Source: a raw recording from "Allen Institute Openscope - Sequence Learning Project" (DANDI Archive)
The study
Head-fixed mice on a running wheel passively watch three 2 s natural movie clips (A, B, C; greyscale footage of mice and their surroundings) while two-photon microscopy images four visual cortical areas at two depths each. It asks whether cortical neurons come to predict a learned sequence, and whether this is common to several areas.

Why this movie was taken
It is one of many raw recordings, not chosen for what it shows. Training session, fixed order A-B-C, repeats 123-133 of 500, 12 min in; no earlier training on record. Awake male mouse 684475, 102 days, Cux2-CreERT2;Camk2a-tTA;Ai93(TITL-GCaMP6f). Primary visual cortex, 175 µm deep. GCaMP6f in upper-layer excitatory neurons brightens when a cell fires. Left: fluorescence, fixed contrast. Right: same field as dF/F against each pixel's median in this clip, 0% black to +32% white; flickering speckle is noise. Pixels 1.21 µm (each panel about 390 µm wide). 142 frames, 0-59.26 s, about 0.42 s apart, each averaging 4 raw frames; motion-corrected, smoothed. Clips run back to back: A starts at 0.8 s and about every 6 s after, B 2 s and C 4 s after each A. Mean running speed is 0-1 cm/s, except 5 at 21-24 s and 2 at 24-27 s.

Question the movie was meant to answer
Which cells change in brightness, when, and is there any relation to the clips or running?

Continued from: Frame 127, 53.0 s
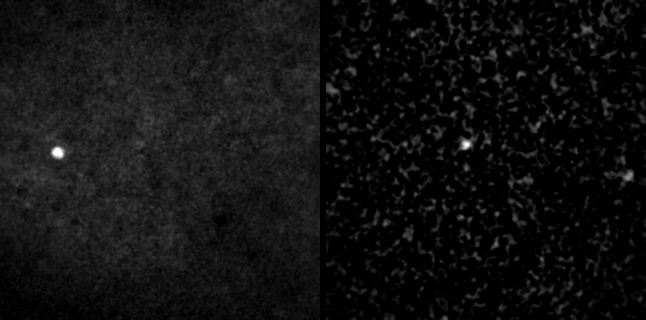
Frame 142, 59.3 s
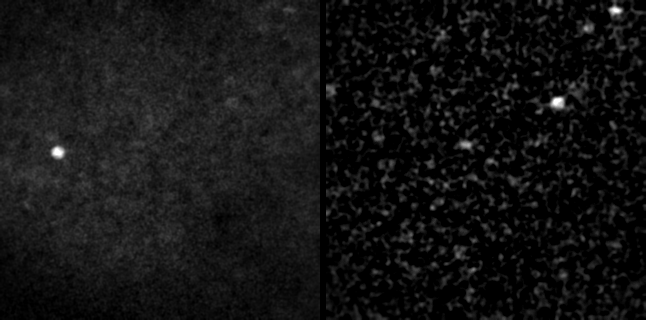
Layer 2/3 ends the clip sparse but with further matches to clip timing, the mouse nearly still. The middle and right-edge cells are silent by 1.0 s into C (53.8 s), when a soma just above the constantly bright cell is active. The left-edge mid-C soma stays silent, its first complete omission, but the late-C soma above and right of the constant cell fires at 54.2-54.6 s. A right-edge soma responds strongly 0.3 s into A (55.1 s), as at 7.1 and 31.1 s, and an upper-right one 1.5 s in.

The compact spot right of centre is bright 1.2 s into B (58.0 s), its usual phase. It is smaller than the nearby somata, so it may be a dendrite in cross-section. At the very end of B (58.8 s) the middle cell fires strongly with its left-edge partner, and both are fading 0.5 s into C.

Now the right-side soma is strong, as early in C at 5.5, 23.5, 29.4 and 41.6 s, so early-C drive is well supported without running, though unreliable. The upper-right cell from late A is also active, so it is not tied to one clip.

The field-wide low again spans A-to-B, so clip-locked neuropil or leaking screen light is plausible.

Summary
Upper-layer excitatory cells of V1 combine visual input relayed through layer 4 with local and feedback signals. Spikes admit calcium, which GCaMP6f reports, so brightening marks recent firing. Throughout, most cells stayed quiet while small groups brightened, usually for one to three frames. The same cells returned at the same moments of the clips, repeat after repeat, so the changing images drove much of this firing; some events were unrepeated and may be spontaneous.

During the run (21-24 s) about eight cells were active per frame, against fewer than two at rest, and groups replaced each other within a second. Firing then thinned, yet strong responses at rest recurred, as at 46.7 and 48.3 s.

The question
The movie answers it largely. A middle cell fired at 8 of 10 B-to-C changes, usually from late B, with a left-edge partner at 7 of them. Two cells marked mid-C: one below and right of the constant cell was clear in 9 of 10 passes, and a lower left-edge soma responded in 9 of 10, with rises from about 10% to 160%. Others marked late C, A's opening (8 of 10), and early-to-mid B. Timing was steadier than size, as reported across weeks for natural movies (PMC8397750).

Running accompanied broader recruitment and the middle cell's largest response, but not the left-edge mid-C cell's, and there was only one bout. Fixed order alone cannot separate visual drive from prediction, and ten repeats cannot show learning. In a recording of this mouse a week later with random clip order, a cell at the matching position fired late in 5 of 8 Bs, four of them followed by A or grey. If it is the same cell, it follows B's images and need not be anticipating C.

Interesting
1. The left-edge and middle cells, about 175 µm apart, fired together at seven B-to-C changes, and the left-edge cell often faded later. They could share a late-B preference or belong to a connected ensemble. The co-firing is clear; its cause is not. Test their trial-to-trial correlation across all 500 repeats against trial-shuffled data, then during grey screen.

2. Immediate neighbours about 14 µm apart fired in turn in two successive As (19.3-19.8 and 25.2-26.1 s), the first before the logged run. This fits intermixed tuning or local inhibition. I am sure of the exchange, but not of the mechanism. Map both receptive fields, then stimulate one cell holographically while recording the other.

3. The field-wide signal rose by about 1-3% from late A to mid-B in every pass. A mid-B rise also appeared with random clip order and in another mouse, so focus drift is unlikely. It was larger where the tissue is brighter, which argues against uniform screen leak as the only cause. Clip-locked neuropil input is likeliest. Record with the laser off, and with a calcium-insensitive red label.

